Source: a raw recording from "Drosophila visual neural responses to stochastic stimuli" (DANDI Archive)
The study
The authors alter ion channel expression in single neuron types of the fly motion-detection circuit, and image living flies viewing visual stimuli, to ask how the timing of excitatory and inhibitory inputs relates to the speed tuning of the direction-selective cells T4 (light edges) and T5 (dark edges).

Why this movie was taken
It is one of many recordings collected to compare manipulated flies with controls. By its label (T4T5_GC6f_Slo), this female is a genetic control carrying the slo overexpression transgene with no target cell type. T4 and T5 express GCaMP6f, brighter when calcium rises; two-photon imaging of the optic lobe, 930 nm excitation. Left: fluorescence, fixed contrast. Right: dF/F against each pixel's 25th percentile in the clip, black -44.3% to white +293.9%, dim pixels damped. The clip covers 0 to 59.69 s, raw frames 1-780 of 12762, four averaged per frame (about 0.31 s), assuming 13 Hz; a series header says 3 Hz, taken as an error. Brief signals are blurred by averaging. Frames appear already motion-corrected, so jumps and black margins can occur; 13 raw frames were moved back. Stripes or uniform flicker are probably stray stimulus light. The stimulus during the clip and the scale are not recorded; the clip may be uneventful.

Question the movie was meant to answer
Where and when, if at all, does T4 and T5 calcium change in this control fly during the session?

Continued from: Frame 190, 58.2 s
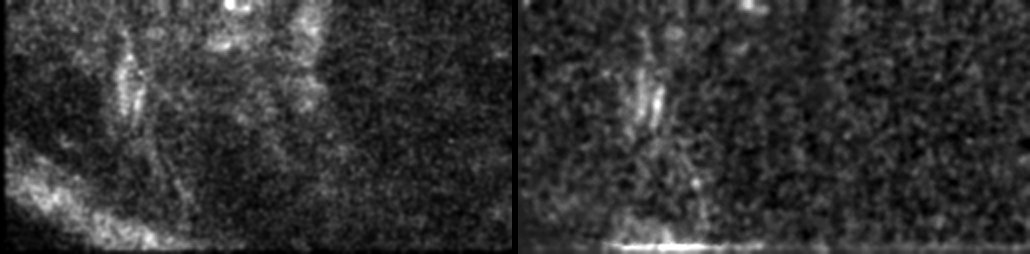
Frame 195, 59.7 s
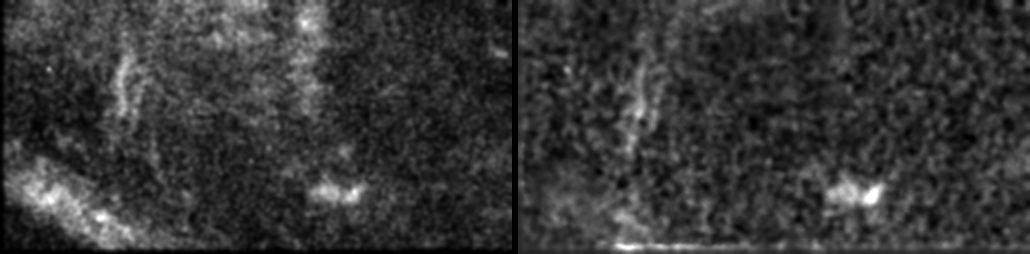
A few T4/T5 arbors beyond the neuropil strip's lower end show another local calcium rise as the clip ends, while the fork fibres and edge band remain active. The arbors sit near rest through 59.1 s, show at most a faint, diffuse lift at 59.4 s, then form a bright two-lobed cluster at 59.7 s in both raw fluorescence and dF/F. GCaMP6f can rise this fast, and the cluster lies close to the site where the sweep of 23.4 to 24.9 s began, rather than on the strip's own path. It could be the start of another sweep in that direction, but its continuation and decay fall outside the clip and the stimulus is unknown.

The fork fibres stay bright until 59.4 s and are weaker at 59.7 s, and the edge band is still about 1.5 times rest, so this bout has lasted more than 2 s. A fine branch reaching toward the strip comes and goes, and slight drift of the brain could contribute to that. The strip shows no dF/F rise, so T4 and T5 end the clip without a population-wide response.

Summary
T4 and T5 compare excitatory and inhibitory inputs from neighbouring points in visual space to detect the direction of moving edges. In this control, T4/T5 stay near resting calcium most of the time, with long quiet stretches at 13.2-18.5 s and 36.6-45.5 s. Early apparent activation (0.3-1.8 s) was mostly misalignment. Activity then comes in bouts. Fibres and the edge band, perhaps cell bodies or dendrites, respond at 7.7-11 s, 32.6-35.4 s and from 57.5 s. Sweeps run along the arbors beside and across the strip from beyond its lower end toward its upper part at 23.4-24.9, 31.4-32.3 and 55.7-56.6 s. Sweeps in the neuropil strip run the opposite way at 33.5-35.4 and 45.8-47.4 s. A last cluster lights up at 59.7 s. Moving edges crossing adjacent receptive fields could recruit arbors in this way, but the stimulus is unknown. No response involves the whole population.

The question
The movie answers where and when, but not why. T4/T5 calcium rises in small groups, typically to 1.4-2.2 times resting fluorescence, at the times above. Resting landmarks keep their pattern through these bouts, sites decay in place, and the same sites respond again in the same order. Another control fly with the same transgene has bouts at nearly the same seconds (about 8, 12, 24, 32-35, 46-47 and 56-59 s; activity correlation 0.61, unmatched by any time shift tested). Two further controls match more weakly but share bouts near 8, 32 and 56-57 s. This makes visual drive likely and chance brain movement unlikely. Small focal contributions remain possible, especially after 53 s, and the spot beside the strip is ambiguous. T4 cannot be separated from T5, and layers cannot be assigned. Only the first 60 s are shown, so speed tuning and the transgene's effect cannot be judged.

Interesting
1. Signals in neighbouring regions travel in opposite directions: one way in the strip, the other way on either side of it, at different times. Lobula plate layers each prefer one direction, for example upward in layer 3 and downward in layer 4 (PMC5582866), so the regions may be such layers. Confidence is high for the sweeps, moderate for the layers. Test: align with stimulus records, reverse edge direction, and label single layers.

2. The sequence from 31.4 to 33.2 s, arbors first and then fork and edge band, returns at 55.7 to 59.4 s in the same order but spread over about twice the time. A slower edge could stretch it, but so could a different stimulus. Confidence is high for the repeat, low for the cause. Test: plot response duration against recorded edge speed, which also bears on the study's question.

3. Fork fibres and edge band brighten together in three bouts, and also in another control fly. They may be fibres and cell bodies of the same neurons, since T4 and T5 somata lie in the lobula plate cortex (PMC4496578), or axons and dendrites. Confidence is moderate for calcium, low for identity. Test: a red nuclear marker, a calcium-insensitive reference channel, and volumetric imaging.

